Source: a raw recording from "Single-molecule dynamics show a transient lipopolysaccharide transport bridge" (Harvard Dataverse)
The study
The authors label one subunit of the LPS transport machine (LptA, B, C, D or E) in bacteria, inferred to be live Escherichia coli, and film single molecules by TIRF, which lights only the cell side next to the coverslip. These proteins carry LPS from the inner to the outer membrane.

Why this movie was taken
It is one of several recordings of labelled LptC, the inner-membrane-anchored subunit, in cells carrying arabinose-inducible extra wild-type LptC. Here arabinose was added (concentration unknown); uninduced cells are the control. Yellow to white: labelled LptC (tag and dye unknown). Blue: cell bodies from one inverted phase-contrast still, taken about 33 s earlier and repeated in every frame, so it cannot show change and may be offset. 150 frames, 0.10 s apart, 0 to 15.2 s of a 51 s recording; no stimulus during the movie. Spot-rich 30.7 µm crop, 0.080 µm per pixel; smoothed, static background subtracted, fixed contrast, no drift or bleach correction. Spots can vanish by bleaching, blinking or leaving the lit zone; some may be dye on the glass.

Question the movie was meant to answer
How do single labelled LptC molecules behave when extra LptC is induced, compared with uninduced cells?

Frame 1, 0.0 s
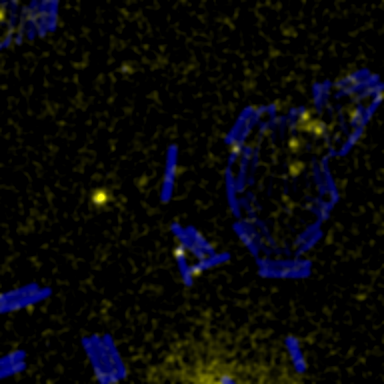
These are probably live E. coli, lying singly, in small groups and in a large packed microcolony whose interior shows poorly in the phase still. In Gram-negative bacteria, the ATP-driven LptB2FG complex pulls LPS out of the inner membrane. LptC, anchored there by one helix, passes it to LptA, which bridges the periplasm to LptDE in the outer membrane. Bridge assembly should restrain LptC, because outer-membrane proteins generally move very little, whereas unbound LptC should diffuse along the inner membrane. Arabinose-induced wild-type LptC may compete with labelled copies for LptB2FG, so the test is whether labelled molecules become more mobile or shorter-lived in place than in uninduced cells.

At the start, only a few labelled LptC signals stand out: a group in the upper part of the microcolony, one on its margin, and two on the small triangular cell cluster. Compact spots suggest molecules that moved little during the exposure, while the broader patches among them could be moving molecules, close neighbours or defocus. One frame cannot separate bound from diffusing LptC. The brightest spot lies away from any outlined cell and is probably dye on the glass, and the hazy glow at the lower edge is not resolvable as single molecules.

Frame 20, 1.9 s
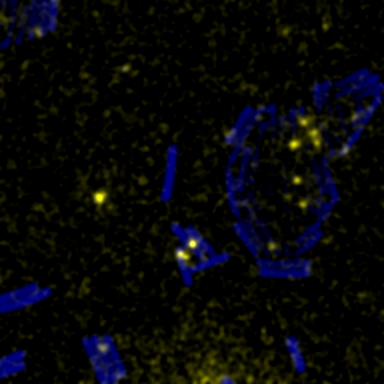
LptC seems to behave in two ways here, with some copies held in place and others changing position. In the upper microcolony, one LptC signal stays within about 0.1 µm at every sampled moment for 1.9 s. Free diffusion at a typical inner-membrane rate of about 0.1 µm²/s would carry a molecule nearly 1 µm in that time, so this copy is probably tethered, plausibly in a bridge to LptDE. The fixed off-cell spot argues against stage drift, though dye stuck under the cells would look equally still.

Lower in the colony, LptC signals shift by several hundred nanometres or are replaced between samples, as expected for unbound copies, but crowding prevents me from linking them as single tracks. On the colony's left margin, one copy holds position until about 1.0 s and then fades, by bleaching, blinking or release. On the triangular cluster, a second signal appears by 1.3 s and stays put. None of this yet shows an effect of induction.

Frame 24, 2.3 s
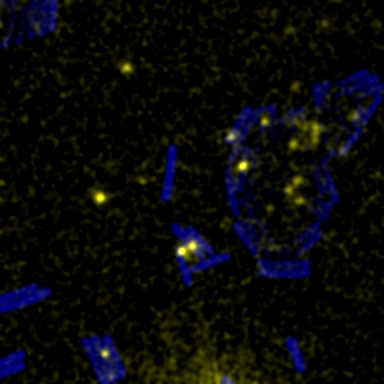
LptC's labelled population turns over quickly here. In the left part of the microcolony, one copy emerges at 2.2 s and is brighter in the same place at 2.3 s, while another strengthens near the upper edge. Recovery from a dark state, slowing after fast motion or entry into the lit zone could each explain this; a similar spot flares away from any outlined cell, so appearance alone does not show bridge assembly.

In the paired cells at the lower left, LptC signals about 2 µm apart alternate but are both visible at 2.2 s. They are probably two intermittently visible copies, since a single membrane protein could hardly cover that distance in 0.1 s.

The probably tethered copy in the upper colony dims without moving, favouring a fluorescence change over release. Three copies below it shift only slightly, but over 0.4 s slow diffusion would look much the same. Induction's effect still needs the control.

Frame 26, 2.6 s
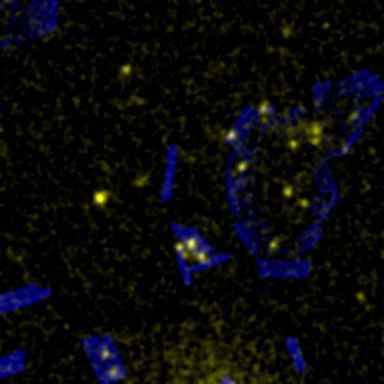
Labelled LptC on the triangular cluster looks loosely confined here instead of firmly held or newly freed. One copy shifts about 0.4 µm in the same direction over 0.3 s and dims, while its neighbour and the off-cell spot move 0.1 µm or less. The shift carries it back to a position it already held at 1.5 s, and its displacements, though as quick as slow inner-membrane diffusion over a few tenths of a second, have stopped growing by about half a second. LptC that is unbridged but corralled, or bound to something itself mobile, would behave this way; alternating neighbours could mimic it. A third copy lights up there at 2.4 s and persists at 2.6 s.

In the left microcolony, the copy that emerged at 2.2 s dims but stays in place, as a tethered LptC would. The left-margin copy dims and recovers without moving, which fits flicker rather than release. At the upper edge, LptC brightens about 1 µm from a signal that remains faintly visible, so a second copy is likelier than a jump. Three central signals become two, with no traceable identities.

Both signals in the paired cells now coexist at 2.4 and 2.6 s, supporting two separate copies.

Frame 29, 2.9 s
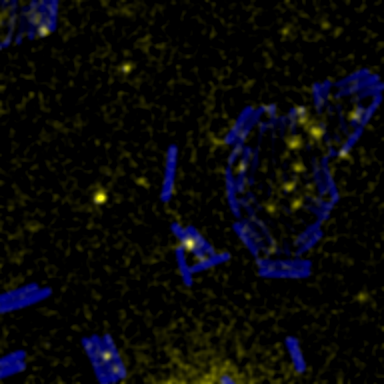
LptC visibility keeps turning over faster than its anchoring can be read. On the colony's left margin, one copy stays bright in place through 2.7 s and is gone by 2.8 s. Such abrupt loss suits bleaching or blinking of a single dye, though rapid departure after bridge release remains possible. Another, low in the colony, fades by 2.9 s; the new signal more than 3 µm away is too distant to be the same molecule.

In the left microcolony, LptC dims, recovers and dims again within about 0.3 µm, strengthening the case for a flickering, confined copy. Two central copies shift roughly 0.4–0.6 µm over 0.3 s, compatible with slow inner-membrane diffusion, while new signals light up around them.

On the triangular cluster, one copy persists while its two neighbours fade. Fluorescent lifetime therefore cannot stand for bridge lifetime here, a limit that will also affect comparison with uninduced cells.

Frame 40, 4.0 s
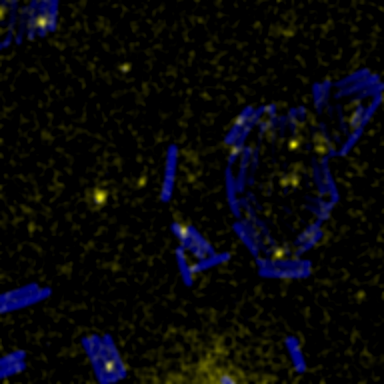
Mobility contrast is now clearer than before: in the upper microcolony one LptC is lit in every exposure within about 0.1 µm for 1.1 s, dimming and recovering. It is the copy followed from the start, since its signal has never gone dark. Its stillness fits a tether, probably through the LptB2FG–LptA–LptDE bridge, although stuck dye would look the same.

A central copy and one at the colony's lower end instead wander over about 0.6–0.8 µm, each lit in every exposure. Their displacements grow with time at roughly 0.08–0.09 µm²/s, not far below the 0.13 µm²/s of the multi-subunit-forming inner-membrane protein TatA (PMC4276291), so these copies are probably unbridged, perhaps as part of a larger inner-membrane complex.

On the triangular cluster, the middle copy and a lower one are lit until 3.3 s. At 3.4 s a third appears about 1 µm away while the middle copy stays put; the lower one then vanishes. The changed pattern at 3.5 s is therefore replacement, not movement. The middle copy is lost by 3.6 s, and the newcomer goes dark at 3.8 s and returns about 0.5 µm away at 3.9–4.0 s, probably blinking instead of bleaching. Fewer bright copies remain across the colony, but this alone does not show bridge release.

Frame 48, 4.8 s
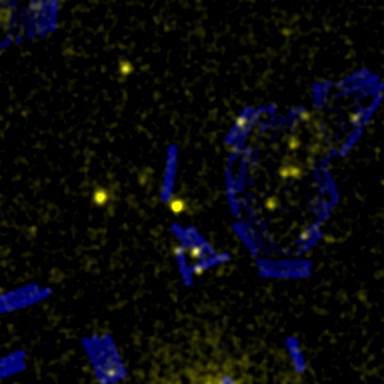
LptC's two mobility classes now sit side by side on the triangular cluster. Two copies about 1 µm apart light up at 4.3 s. One stays within roughly 0.15 µm through 4.8 s, as a copy held in an LptB2FG–LptA–LptDE bridge might. Its neighbour dims and slips about 0.4 µm away, perhaps unbridged or partly engaged, though a single short path proves neither. A third lights up at 4.8 s.

On the microcolony's upper-left margin, another copy brightens at 4.1 s and barely moves for 0.7 s. The long-lived upper copy also keeps its place while flickering. At the lower end, LptC shifts only about 0.25 µm before fading by 4.7 s, so it looks more confined than its earlier wandering suggested. Fresh central signals reverse the apparent loss of copies, favouring changing visibility over depletion.

Two off-cell spots also stay fixed, one of them flickering, so stillness alone cannot prove tethering. The very bright arrival beyond the single cell's pole at 4.8 s is probably dye landing on glass.

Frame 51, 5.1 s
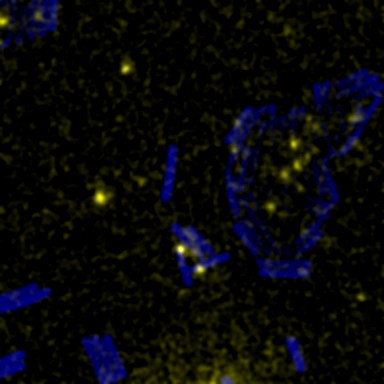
Neighbouring LptC copies in the central microcolony separate, as expected if one is restrained and the other free. One stays within about 0.2–0.3 µm, while its partner moves roughly 0.5–0.6 µm away, mostly in the first 0.1 s. That step fits unbridged diffusion in the inner membrane, although replacement by a newly lit copy would look similar. The long-lived upper copy still keeps its place, supporting a tether.

On the triangular cluster, the lower copy holds within about 0.15 µm. The left copy goes dark at 4.9 s and is bright again within about 0.3 µm by 5.0 s, so blinking is likelier than release and recapture. The middle copy dims almost in place and is gone by 5.1 s, probably another dye loss.

The very bright off-cell spot vanishes between 5.0 and 5.1 s without moving. It may have been a briefly adsorbed particle that left the glass, or dye that bleached.

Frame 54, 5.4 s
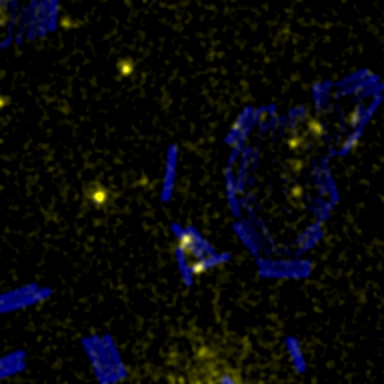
LptC in the central microcolony now looks more restrained than the previous note implied. The pair that had just separated stays put: one copy goes dark at 5.2 s and returns within about 0.15 µm, while the other holds within 0.2 µm until it disappears by 5.4 s. The earlier jump could therefore be diffusion followed by capture, or simply a newly lit copy, and its support for free diffusion weakens. A lower neighbour creeps about 0.3 µm, roughly what slow diffusion allows in this time. The long-lived upper copy remains fixed, still consistent with bridge tethering.

On the triangular cluster, two more LptC signals appear at 5.2 s. The middle one lasts a single sample; the upper one brightens and shifts nearly 0.5 µm toward the left copy by 5.4 s, so it may be mobile. The left copy holds within about 0.2 µm before vanishing, probably by dye loss, since the pair was still about 1 µm apart at 5.3 s. The lower copy dims and recovers nearly in place.

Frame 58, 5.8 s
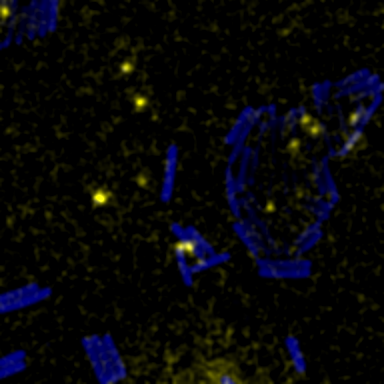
Two LptC copies on the triangular cluster move in a way that fits loose or absent tethering. At 5.6 s a signal lights up where the left copy had vanished, supporting dye blinking over release. The upper copy then steps about 0.6 µm by 5.7 s, bringing the two from about 0.9 to 0.6 µm apart, and they keep that spacing at 5.8 s. Inner-membrane diffusion allows such a step, though exchange between blinking neighbours could mimic it. The lower copy creeps roughly 0.5 µm while fading, so it now looks less firmly held than earlier notes suggested.

Restrained LptC persists in the upper microcolony. The long-lived copy stays within about 0.1 µm, as a bridge-bound molecule should. Nearer the edge, a second signal splits briefly in two at 5.5–5.6 s and scatters over about 0.5 µm, so it is probably two flickering copies or one mobile one. A third brightens about 1 µm from it and holds its place for 0.2 s. Both lower central signals fade; the one that brightens some 2.4 µm away sits where a copy had been lit until 5.2 s, so it is probably that copy recovering from a dark state. A fresh off-cell spot is equally still, so dye on the glass remains an alternative.

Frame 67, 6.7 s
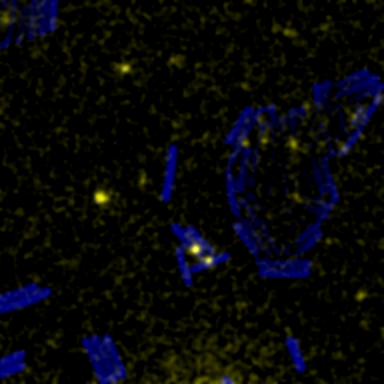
LptC gives two clear signs of unbridged diffusion in the inner membrane. On the triangular cluster, the middle copy stays lit in every exposure and creeps about 0.6 µm along the cells in 0.9 s, roughly 0.07 µm²/s, while the off-cell spot barely moves. Near the colony's upper edge, another copy travels about 0.9 µm outward between 5.9 and 6.6 s, also lit throughout, at roughly 0.15 µm²/s. Unbroken visibility and small steps make replacement by a neighbour unlikely in both cases, and these rates are near that of another inner-membrane protein, TatA (0.13 µm²/s; PMC4276291).

The middle copy's left neighbour moves away, widening their gap from about 0.6 to 1.2 µm by 6.1 s, then vanishes, by dye loss or departure. Below them, a copy brightens at 6.4–6.5 s and stays nearly put, about 0.7 µm from the earlier faded one, so it may be another molecule.

In the upper microcolony, one LptC holds within about 0.1 µm throughout, as a bridge-bound copy should. A lower copy goes dark at 5.9 s, returns in place at 6.1 s and vanishes again, favouring blinking of a restrained molecule.

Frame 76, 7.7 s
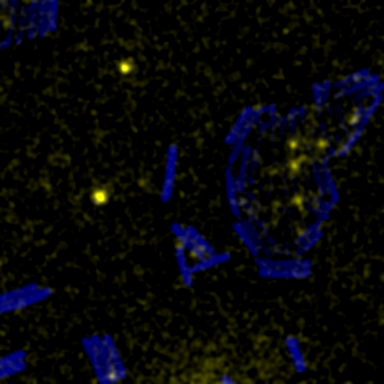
LptC on the triangular cluster now looks restrained after moving. The middle copy, which had crept about 0.6 µm, stays within roughly 0.35 µm through 7.5 s, with displacements that no longer grow with time, and is almost lost by 7.7 s. It may have engaged a bridge after diffusing, but slow diffusion could also give so short a pause by chance. Its lower neighbour is bright at 6.9 s, weak at 7.0 s and unresolved by 7.3 s. The middle signal elongates at 7.0–7.1 s, perhaps through motion or a second copy nearby.

In the upper microcolony, one LptC keeps its place within about 0.1 µm for the whole second, dimming at 7.5 s and recovering, as a bridge-bound copy should. Another emerges about 1.5 µm below it and reappears close by at 7.7 s. A central signal darkens, then returns within about 0.3 µm of its earlier site by 7.5 s, favouring blinking of a confined molecule. More visible copies therefore need not mean new bridge assembly.

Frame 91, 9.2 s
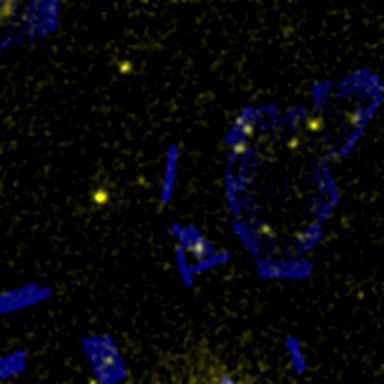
Labelled LptC still splits into restrained and mobile copies. On the triangular cluster, two copies light up by 8.4 s. One travels nearly 1 µm along the lower cell to its pole by 9.0 s. It is lit in every exposure and never steps more than about 0.4 µm, so it is probably a single molecule; its rate of roughly 0.16 µm²/s outpaces the earlier slow creepers and fits unbridged inner-membrane diffusion. The other keeps within about 0.4 µm of where the middle copy dimmed at 7.7 s. That copy may have recovered from a dark state, though its extra brightness suggests two overlapping molecules.

In the upper microcolony, one LptC stays within about 0.1 µm in every exposure for 1.5 s, as bridging predicts. A copy nearer the upper edge is dark at 8.5–8.7 s, returns in place at 8.8 s and nearly doubles in brightness at 9.2 s, by blinking and then perhaps by a second copy lighting up beside it. At the lower left, LptC holds from 8.2 to 8.7 s, shifts about 0.6 µm in 0.3 s, then pauses: possibly release and re-engagement, or merely slow diffusion.

The upper-left margin gains signals while the centre darkens, so fluorescence turns over without showing net bridge assembly.

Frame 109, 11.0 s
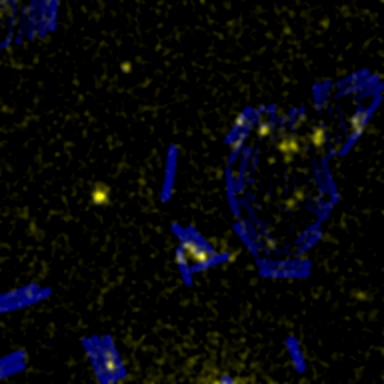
LptC in the upper microcolony shows sustained restraint. One copy stays within about 0.15 µm in every exposure for 1.8 s, as bridging through LptA to LptDE predicts. A neighbour about 0.7 µm away flickers nearly in place from 9.5 s. Nearer the upper edge, a bright copy stays compact until 9.7 s and leaves only a faint, diffuse patch in the next exposure. About half its light is lost at once, falling back to the level seen before it brightened at 9.2 s. A dye switching off explains that better than release from the bridge, which would spread the light without removing it. A dimmer copy then shows about 0.4 µm away and moves nearly 1 µm by 11.0 s, as an unbridged one might.

Low in the colony, LptC drifts about 1.3 µm along one path by 10.7 s, lit in nearly every exposure, at roughly 0.12 µm²/s; this is inner-membrane diffusion, not stable bridging. On the triangular cluster, one copy holds until 10.2 s, is dark at 10.4 s, and signal returns within about 0.4 µm, probably blinking. By 11.0 s two or three copies are lit there, which need not mean new bridges.

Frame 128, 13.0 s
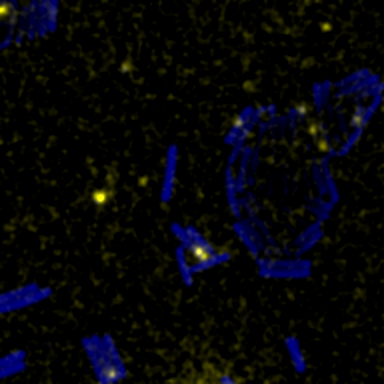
The longest-held labelled LptC is lost here. The upper-colony copy, never dark since the recording began, disappears in a single 0.1 s step at 12.1 s and does not return by 13.0 s. One-step loss marks it as a single dye molecule held in place for 12 s; bleaching most likely ended the signal, so any bridge it belonged to may have lasted longer.

Low in the microcolony, LptC gives the best case yet for unbridged movement in the inner membrane. One copy, lit in every exposure, moves about 0.6 µm away from the colony's lower end by 11.3 s, reverses, and moves about 1.2 µm toward that end by 12.6 s before fading. A rate of roughly 0.1 µm²/s and the reversal suit random diffusion, so active transport need not be invoked. The off-cell spot stays put.

On the triangular cluster, the LptC at the lower cell's pole settles within about 0.3 µm after 11.2 s while flickering, nearly dark at 11.6 s and gone by 13.0 s. Bridging could hold it there, as could glass-bound dye. The middle site also stays occupied, probably by overlapping copies.

Two margin sites at the colony's upper left go dim and recover nearby, favouring blinking. By 13.0 s the centre and the upper-left interior are dark, including a copy lit there until 12.1 s. Dye loss or release could explain that one.

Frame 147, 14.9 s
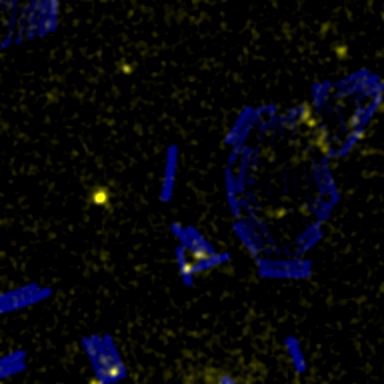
LptC on the triangular cluster shows contrasting mobility between neighbouring copies. One lights up on the lower cell at 13.1 s, about 0.65 µm from where the pole copy was last seen, and moves about 1 µm along the cell by 14.3 s. It is lit in nearly every exposure and takes steps of about 0.3 µm or less, so it is probably one molecule diffusing unbridged at roughly 0.09 µm²/s; it may be the pole copy set loose, though a new dye lighting up would look alike. The middle site stays within about 0.4 µm and elongates at 13.6 s, supporting two overlapping, restrained copies. The left one darkens and returns within about 0.5 µm more than once, probably by blinking. All signals there dim or vanish at 14.6 s while the off-cell spot stays bright; two sites recover by 14.9 s, so collective bridge release is unlikely.

In the colony's right-hand arm, LptC keeps within about 0.3 µm for 1.9 s, as bridging predicts. Low in the colony, a copy reappears and holds within about 0.3 µm for 0.6 s, while upper patches darken and recover. None of this isolates induction's effect without the control.

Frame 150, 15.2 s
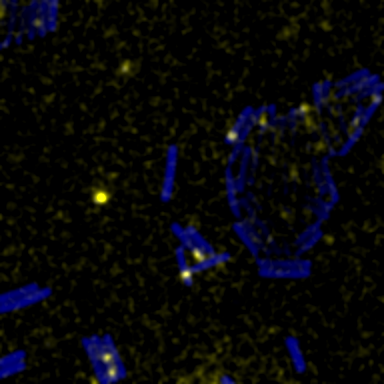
Restrained LptC copies keep flickering in and out of view. In the paired cells at the lower left, one copy nearly vanishes by 15.1 s and returns within about 0.2 µm at 15.2 s, while its neighbour, some 1.3 µm away, stays lit. This favours dye blinking over release and recapture. At the colony's upper-left margin, one copy relights at 15.0 s where it was last bright at 14.8 s, and a second lights up inward of it; both stay within about 0.2 µm. The return to the same site fits a blinking, held molecule, though 0.2–0.3 s is too short to exclude slow diffusion.

In the right-hand arm, LptC signal shifts about 0.8 µm by 15.2 s, probably because two flickering sites alternate, since both were visible at 14.9 s. On the triangular cluster, the left copy creeps about 0.5 µm, while the middle signal tightens and brightens at 15.1 s before elongating again, fitting two close copies.

This recording shows restrained and mobile LptC coexisting after induction; whether extra LptC shifts that balance requires the uninduced control.

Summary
In Gram-negative bacteria, LptB2FG extracts LPS from the inner membrane, and LptC passes it to LptA, which bridges to LptDE in the outer membrane. Bridging should hold LptC nearly still, as linkage to outer-membrane proteins does for TolA (PMC5852019), while unbridged copies should diffuse.

From 0.0 s, labelled LptC shows a range of mobility. One copy in the upper microcolony is lit in every exposure from 0.0 to 12.0 s, spread by only about 0.04 µm along each axis, and disappears in one step at 12.1 s. Other copies move while continuously or nearly continuously lit, at roughly 0.07–0.16 µm²/s: near the colony's upper edge (0.9 µm, 5.9–6.6 s), along a cell of the triangular cluster (nearly 1 µm, 8.4–9.0 s, and about 1 µm, 13.1–14.3 s), and low in the colony, where one drifts 1.3 µm (9.2–10.7 s) and later reverses and moves 1.2 µm (11.3–12.6 s). These rates are near 0.13 µm²/s for TatA and below 0.4 µm²/s for a one-helix model protein (PMC4276291). Many signals disappear and return nearby, probably by blinking. Colony signals are fewer by 15.2 s, but bleaching alone could explain that. No progressive change in LptC behaviour is evident.

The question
The movie answers this partly. Some LptC looks restrained (the upper-colony copy, 0.0–12.0 s), as bridging predicts; other copies diffuse (5.9–6.6, 8.4–9.0, 9.2–10.7, 11.3–12.6 and 13.1–14.3 s), as unbridged LptC would. Competition from extra wild-type LptC for LptB2FG could produce the mobile copies, but so could a normal unbridged pool, and arabinose was present throughout.

A rough comparison with sister recordings, limited to tracks over cells, points weakly toward competition. Nearly motionless half-second stretches make up about 15–20% in three induced fields, this one included, and 27–30% in two uninduced fields. Among spots of similar brightness the gap narrows to 13–19% against 21–24%. Two control fields are few, and still dye off the cells is at least as common there, so stuck dye could create the difference. Mobile LptC is present with and without induction. More fields, tracked cell by cell with stuck dye removed, are needed.

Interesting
First, one LptC stayed put for 12 s without going dark and was lost in one step. That it was a single molecule is nearly certain. It could be held in a bridge, which would then last at least 12 s, or be dye stuck on the glass beneath the cell, since the off-cell spot is just as still. I favour the bridge; confidence is low to moderate. Two-colour imaging with LptD, or an LptC mutant unable to bind LptA, would separate these.

Second, some LptC appears to move and then pause (5.1–5.4 and 6.7–7.5 s). This could be bridge capture, or slow diffusion by chance. Confidence is low. Faster tracking, repeated with the same LptC mutant, would test it: pauses from capture should become rarer.

Third, LptC signals are uneven among cells: the two isolated single cells show no clear spot in any of the 150 exposures, whereas the triangular cluster shows one in all but a few. Labelling, LptC abundance or cell contact with the glass may differ; arabinose induction also varies between cells in its timing (PMC3935871). The pattern is clear in this small sample, its cause unknown. Counting molecules per cell alongside a membrane dye and an induction reporter would help.

